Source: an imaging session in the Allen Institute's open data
# A motor cortex neuron falls quiet after water but gets no better at earning it

For 26 minutes, one neuron in a mouse's motor cortex controlled a water spout. Whenever the cell became active, the spout slid towards the mouth. Mice usually learn within minutes to drive such a cell harder. Here the cell was no better at the end than at the start, and the same activity, replayed from random starting times, brought the spout in just as often.

Yet the neuron was tightly bound to the task's outcome. Once water came, it almost stopped bursting for five seconds. On many trials the spout arrived but the water was late, and on those the cell often carried on bursting for up to three seconds. One neighbour fell quiet with it after water, while two others tended to fire as the pause began or ended.

## The circuit and the task

Layer 2/3 of primary motor cortex is a sheet of interconnected excitatory neurons, held in check by local inhibitory cells. It combines input from sensory cortex, frontal cortex and thalamus, and feeds the deeper cells that send commands to the brainstem and spinal cord. A brain–computer interface gives one of its neurons a new, artificial output, so that the experimenter knows exactly which activity is being rewarded.

The mouse was a head-fixed female about six and a half months old, whose excitatory neurons made the calcium indicator GCaMP6s. Five cells were followed by two-photon microscopy, 125 µm below the surface. One, the conditioned neuron, moved the spout. Each trial began with the spout withdrawing and a tone. The cell then had 10 seconds to bring the spout 6 mm closer, in ten steps that came faster the further its fluorescence exceeded a fixed threshold. Once the spout had arrived, a detected lick released water. After water, the next trial waited for the cell's fluorescence to fall below threshold. The spout arrived on 69 of 118 trials, and the mouse collected water on 65. The other 49 trials were misses.

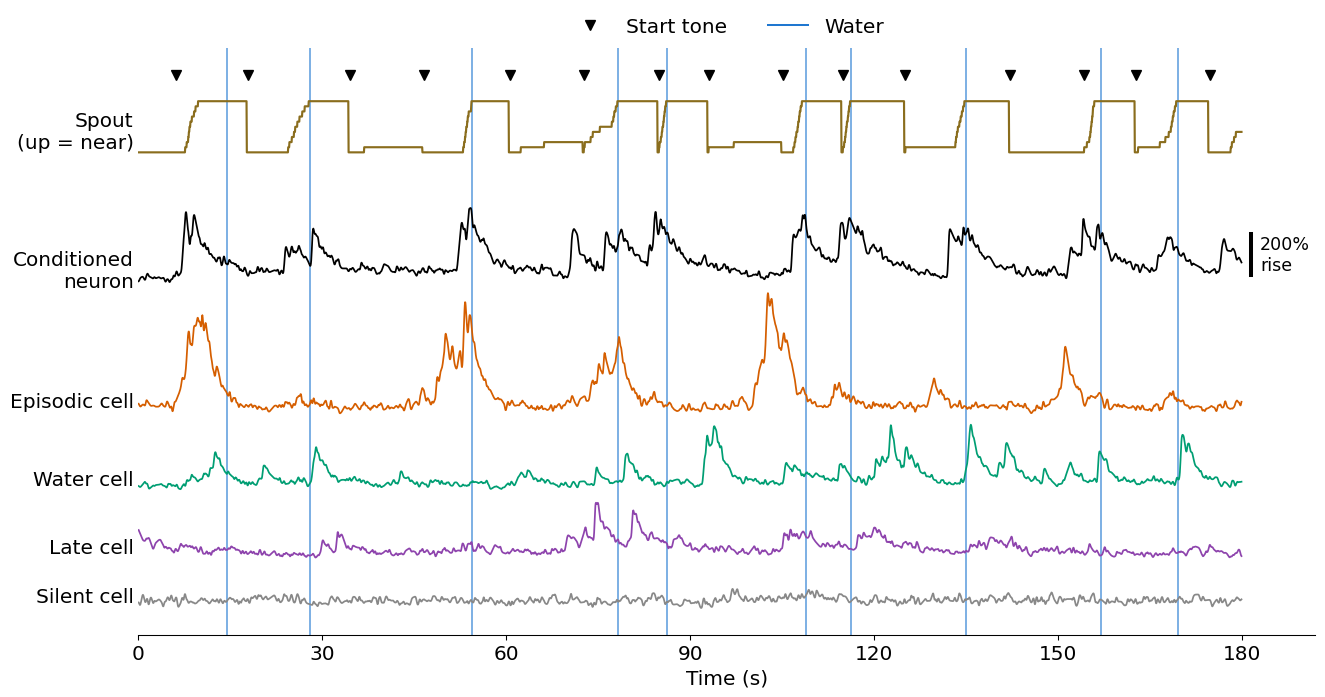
The figure shows three minutes of the session. The four other cells, neighbours in the same field of view at unknown distances, had no control over the spout and are named here for their behaviour. The episodic cell fired in long, large waves. The water cell and the late cell produced shorter events. The silent cell produced none, which makes it a rough witness for background light and optical artefacts.

A "burst" below means an abrupt rise of at least 60% of resting fluorescence, probably several spikes. "Activity" means fluorescence corrected for its slow decay. Imaging of this kind misses most single spikes (Huang et al., 2021, eLife), so a cell that stops bursting may still be firing a little.

## 1. The conditioned neuron moved the spout with short runs of bursts

The conditioned neuron burst 214 times, or 8.4 times a minute, with a median rise of 125%. Three quarters of these bursts came in runs, typically 1.5 seconds apart. One to two seconds after a burst, another was twice as likely as usual, and this excess was gone after four seconds.

Runs mattered because the fluorescence faded slowly. An isolated burst decayed with a time constant of 2.7 seconds, against 1.1 to 2.4 seconds in the other active cells, so successive bursts piled up. Two or three bursts fell in the five seconds before 48 of the 69 arrivals. In contrast, 26 of the 49 misses contained no burst at all. The spout typically stood still and then covered most of its path in about two seconds. The control signal lagged the cell by a median of 0.5 seconds, matching the delay reported for this system (Daie et al., 2026, bioRxiv preprint).

The runs probably reflect input that stays raised for a few seconds, perhaps during a bout of movement. They did not need a trial in progress: during an unexplained half-minute break in the task, the cell went on bursting. The slow fading more likely reflects calcium clearance and the indicator than continued firing, although the two cannot be separated here.

## 2. Runs stopped when water came, rather than when the spout arrived

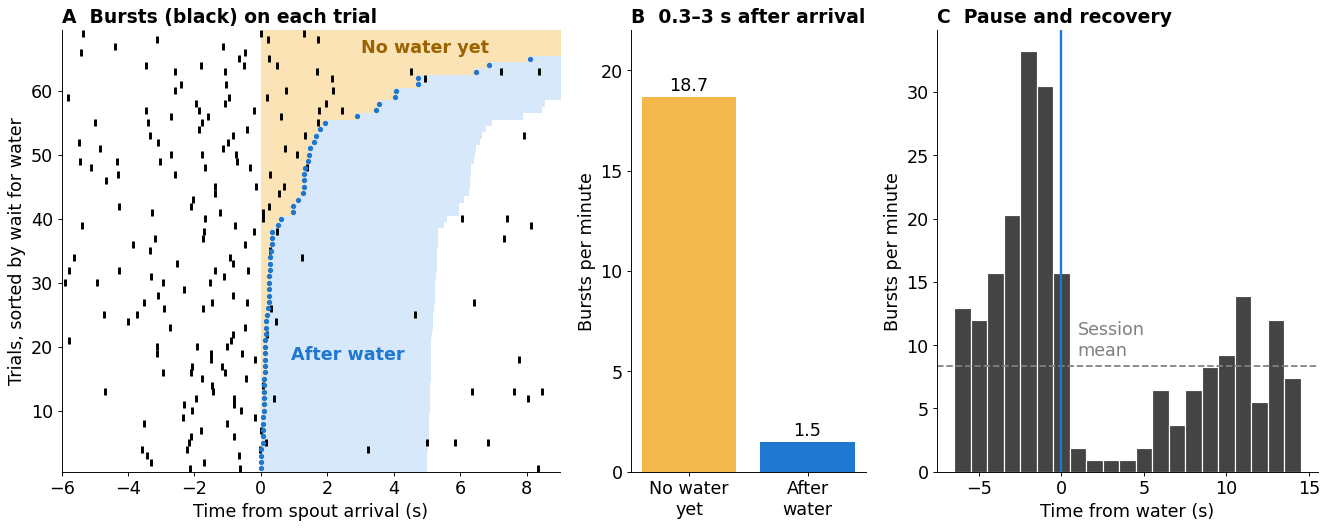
From half a second to five seconds after water, the conditioned neuron burst only 1.2 times a minute, one seventh of its average rate. It did not burst at all in that interval after 60 of the 65 rewards. The rate recovered to 4.9 a minute at five to eight seconds and was back to average by eight to twelve (panel C).

The peak before water is guaranteed, since bursts are what bring the spout. The pause afterwards could be trivial too, if the cell simply tires after a run. An accident of this session tests that. On 40 trials water followed arrival promptly, with a median delay of 0.12 seconds. On 25 it came one to eight seconds later, and on four it never came. The lick sensor registered few contacts, and the brain jolted at arrival just as much on delayed as on prompt trials. The mouse therefore probably tried to lick on both kinds of trial, and sometimes missed or went undetected.

The cell reached arrival in nearly the same state on prompt and delayed trials, at 213% and 202% above rest. Between 0.3 and 3 seconds after arrival, however, it burst 18.7 times a minute while water was still outstanding, doing so on about half the delayed trials. Once water had been there for 0.3 seconds, the rate was 1.5 a minute (panels A and B; blue marks the five seconds after water). That is 17 bursts in 55 seconds against 3 in 121 seconds, a difference that shuffling the delays among trials did not reproduce (p < 0.001). Counting from the instant of water raises the second rate to about 3 a minute. With the cell's recent bursts and the spout's arrival taken into account, the rate during the pause was about a fifth of its expected value (95% interval 10–47%). Knowing when water came also improved predictions in each of six held-out portions of the session.

Brain movement does not explain the pause. The image shook for about three seconds after water, presumably from licking, but the cell stayed quiet after the shaking ended. Away from water, comparable shaking went with twice as many bursts. The silent cell's brightness wavered by only about 4%.

Two things limit the reading. Runs also ended without water: once a wait had lasted three seconds, the cell burst only once in a total of 47 seconds. At most, then, water cut short a run that would soon have stopped anyway. Also, the mouse's own lick set the delay, so whatever kept the cell bursting might also have spoiled the lick.

The most likely mechanism is a change of action. If the neuron takes part in a movement or posture that the mouse abandons in order to drink, water would remove its drive. Active inhibition during drinking would look the same. The task also favoured a pause, since the next trial could not begin until this cell was quiet.

## 3. Sixty-five rewards did not strengthen the cell

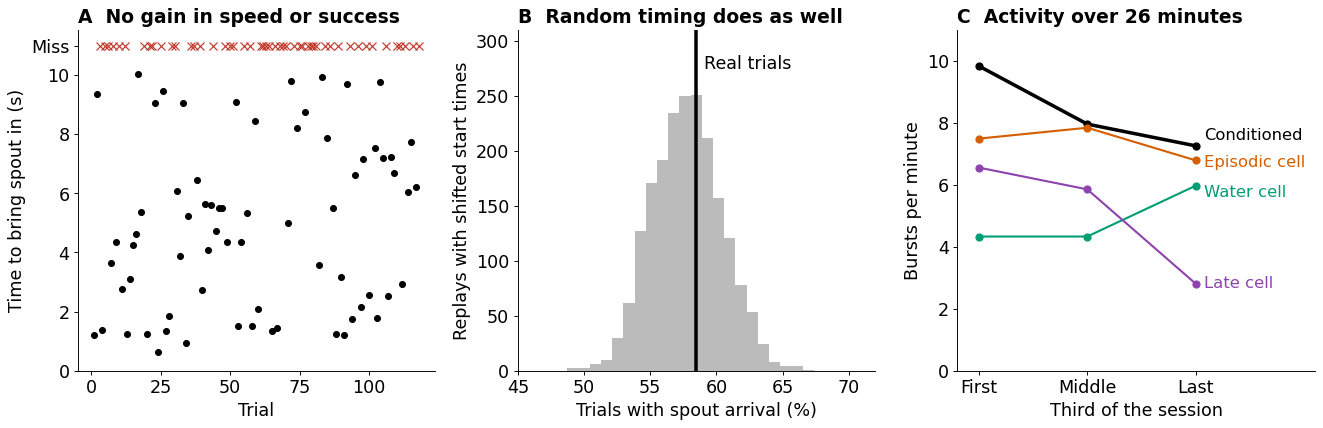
In a larger study of this task, success rose by an average of 23% within 40 trials, and the conditioned neuron's response roughly doubled (Daie et al., 2026). Nothing like that happened here. The spout arrived on 24 of 39, 21 of 40 and 24 of 39 trials in successive thirds of the session. The median time to arrival went from 4.1 to 5.0 to 6.1 seconds, a slowing that could be chance (p = 0.09; panel A). The cell's burst rate went from 9.8 to 8.0 to 7.3 a minute (panel C), and the size of its bursts showed no trend.

Nor did the cell fire at especially useful times. Replaying its fluorescence through the spout's rule reproduces the outcome of 95% of real trials. With the start times shifted at random, the same activity brings the spout in on 58% of trials (95% range 53–63%). The real figure was also 58% (panel B). This tests timing only; with no usable recording from before the task, the cell's overall activity could have been raised from the first trial.

The start of a trial had at most a weak effect. Bursts rose from 6.9 a minute in the two seconds before the tone to 12.1 in the two seconds after. Some rise is expected, because trials begin either after a reward pause or after a miss, and both are quiet periods. Allowing for recent bursts and water, the rate rose by a factor of 1.4 (interval 1.0–2.0), and the tone did not improve held-out predictions. This may reflect the choice of cell, since the larger study deliberately conditioned neurons that responded weakly at trial start.

The field of view drifted about 7 µm, but the cell's resting brightness held steady and its bursts did not shrink, so learning was probably not hidden by a fading signal. Why the cell did not improve is a guess. Its runs already earned two and a half rewards a minute, which may have left little pressure to change. The half-second lag cannot be the whole reason, since other mice learn with it.

## 4. A neighbour fired in long episodes that rarely began after water

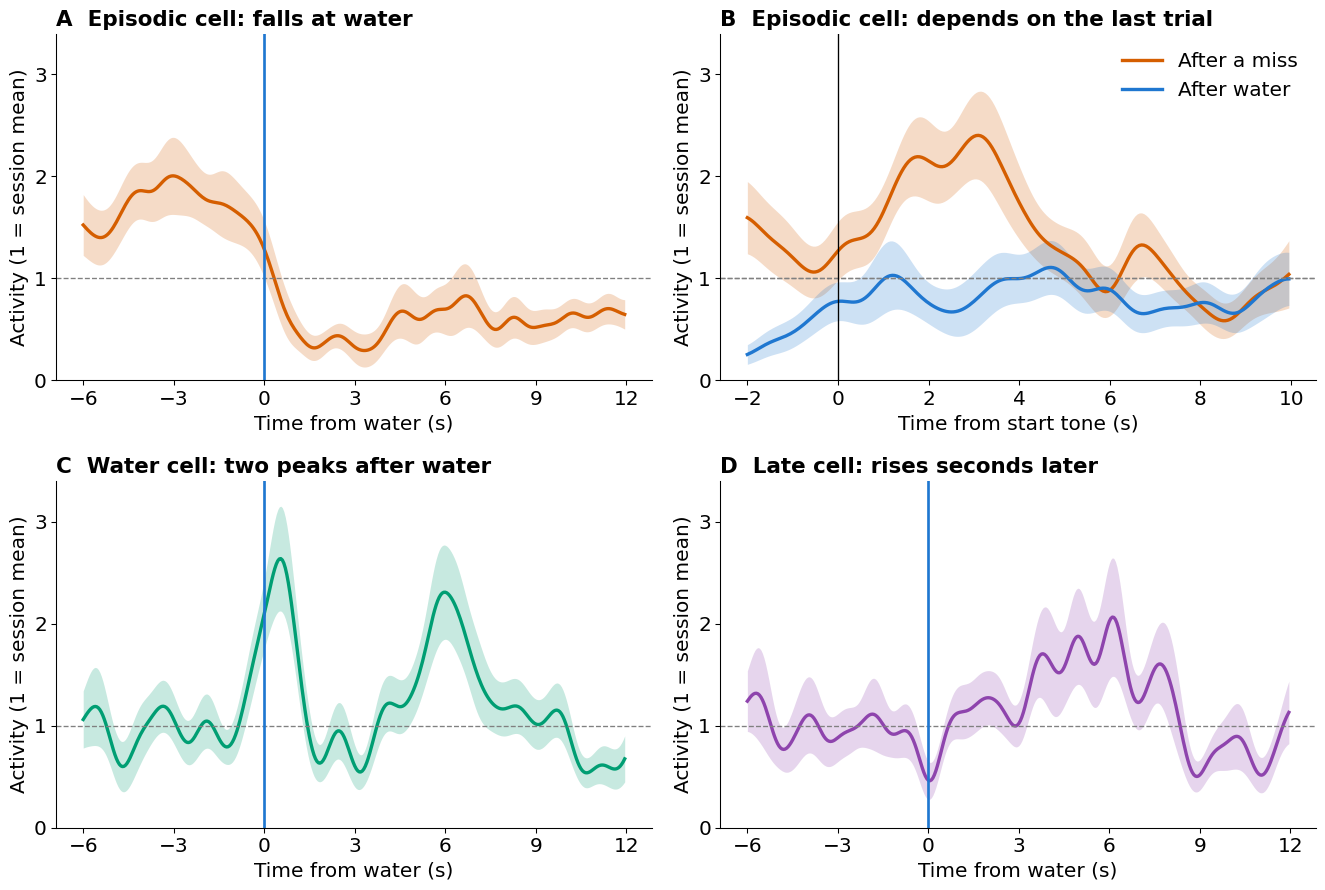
The episodic cell produced 36 large episodes, with a median length of 6.5 seconds and a median peak 320% above rest. They filled 16% of the session and held 64% of its activity. Its isolated events decayed with a time constant of little more than a second, so the length of the episodes points to sustained firing.

This cell was about twice as active as usual in the seconds before water and fell to less than half its average afterwards (panel A; shading shows standard errors). Episodes began 0.5 times a minute in the ten seconds following water and 2.0 times a minute at later times.

In the three seconds after arrival, the cell was about four times as active while water was outstanding as after water had been given. Part of that gap predated the wait: on delayed trials it was already 1.5 times as active before the spout arrived. The difference survived matching trials for this head start (p < 0.01). In the ten longest waits that ended in water, however, the cell had mostly faded before the successful lick, from 4.6 to 1.4 times its average. An episode may therefore accompany something that gets in the way of licking, as well as being held off by drinking.

Because this cell did not control the spout, the task's rules cannot directly have produced its pattern. Falling quiet after water is therefore not special to the neuron being rewarded. It probably belongs to a broader state that the conditioned neuron happened to share.

## 5. The episodic cell was more active after a miss than after a reward

In the first five seconds of a trial, before any water, the episodic cell was 2.3 times as active if the previous trial had been a miss as if it had been rewarded (48 and 65 trials, p < 0.01; panel B). The difference appeared in both halves of the session, though more weakly in the second, and whether or not the new trial succeeded. After misses, ten episodes began within three seconds of the tone, where chance would give about three.

This resembles a signal to try harder after failure, but a simpler account fits. The difference was already present before the tone, and a second consecutive miss added nothing. A tone following a reward came a median of 7 seconds after the last water, whereas a tone following a miss came 20 seconds after it. The cell may simply remain suppressed for ten or more seconds after drinking, with the start of a trial able to trigger an episode once that wears off. This session cannot separate a memory of failure from recovery after reward.

The effect did not clearly reach the spout. The conditioned neuron's early activity was similar after misses and rewards. The spout arrived on 69% of trials after a miss and 52% after a reward, an uncertain difference (p = 0.09).

## 6. Two other cells peaked at the edges of the pause

In the eight seconds after water, the conditioned neuron and the episodic cell ran at 0.5 to 0.6 times their activity at other times. The water cell ran at 1.9 times and the late cell at 1.8 times. The silent cell's signal stayed at 0.96. Different cells were thus active after water, with changes in opposite directions that a shared optical artefact would be unlikely to produce.

The water cell had two peaks (panel C). In the first 1.2 seconds after water its activity was 2.4 times its average. It then dropped below average while the mouse presumably licked, and peaked again at about six seconds, as the conditioned neuron's pause was ending. The late cell had no early peak, but reached 1.6 times its average between four and eight seconds (panel D). Each of these rises exceeded those at randomly shifted times (p < 0.001). They were tendencies, though: the water cell gave a clear early burst after only 13 of 65 rewards.

The water cell did not need water. Its rise began just before delivery, and it was no less active while the mouse waited at a dry spout than just after water, so it may follow attempts to lick. One guess is that its two peaks mark entering and leaving the act of drinking. Reward is also known to recruit, across the cortex, a class of interneurons that release excitatory cells from inhibition (Szadai et al., 2022, eLife), which could contribute to the early peak.

The second peak fell close to the next tone, where it could be mistaken for preparation. But before tones that followed a miss, the water cell was only about a third as active. Its activity before a trial was probably an aftermath of the previous reward, or of the spout still being within reach.

Both cells changed over the session. The water cell's early response was 2.4 times as large in the second half as in the first (p = 0.03), although a second measure of the same response did not confirm this (p = 0.17). The late cell's bursts fell from 6.6 to 2.8 a minute between the first and last thirds, while it kept its preference for the time after water. Tissue drift could account for either change, so neither is good evidence of plasticity.

## 7. Cells shared a state without sharing their bursts

Among the active cells, only the conditioned neuron and the episodic cell had appreciable common activity. Their second-by-second correlation was 0.16 (p < 0.001), against −0.03 to 0.06 for the other five pairs. The conditioned neuron tracked the silent cell's background signal almost as closely, but the pair's correlation was still 0.13 after allowing for this light and for brain movement. It remained 0.16 with the time after water left out. Away from water, the conditioned neuron burst 15.7 times a minute during its neighbour's episodes and 9.8 times a minute outside them.

The coupling had no detectable fine timing, although only half the imaging frames were logged, which blurs burst times. Fifteen of the conditioned neuron's bursts fell within 0.2 seconds of one in the episodic cell, just the number expected from their slow co-variation. Three quarters of its bursts occurred outside the episodes altogether. This is what two cells would do if a slow common input made both more excitable, while separate inputs set off each burst. It argues against one cell strongly driving the other, or one's light leaking into the other's signal.

## What this says about the circuit

In this mouse, all four active cells varied with how recently water had come, even though performance did not improve during the session. The conditioned neuron rose before reward and fell promptly after it, much as a neuron under deliberate control might. Runs of bursts that were there from the first trials, the rule that turned runs into water, and the pause that followed water were enough to give that appearance.

Five hand-picked cells cannot show how common each role is. Body movements were not measured directly, and water always came with a lick, so the states described as waiting and drinking may be particular movements of the limbs, jaw or tongue. Withholding water on randomly chosen arrivals, and giving it unearned in the middle of a run, would test whether water itself silences these cells.

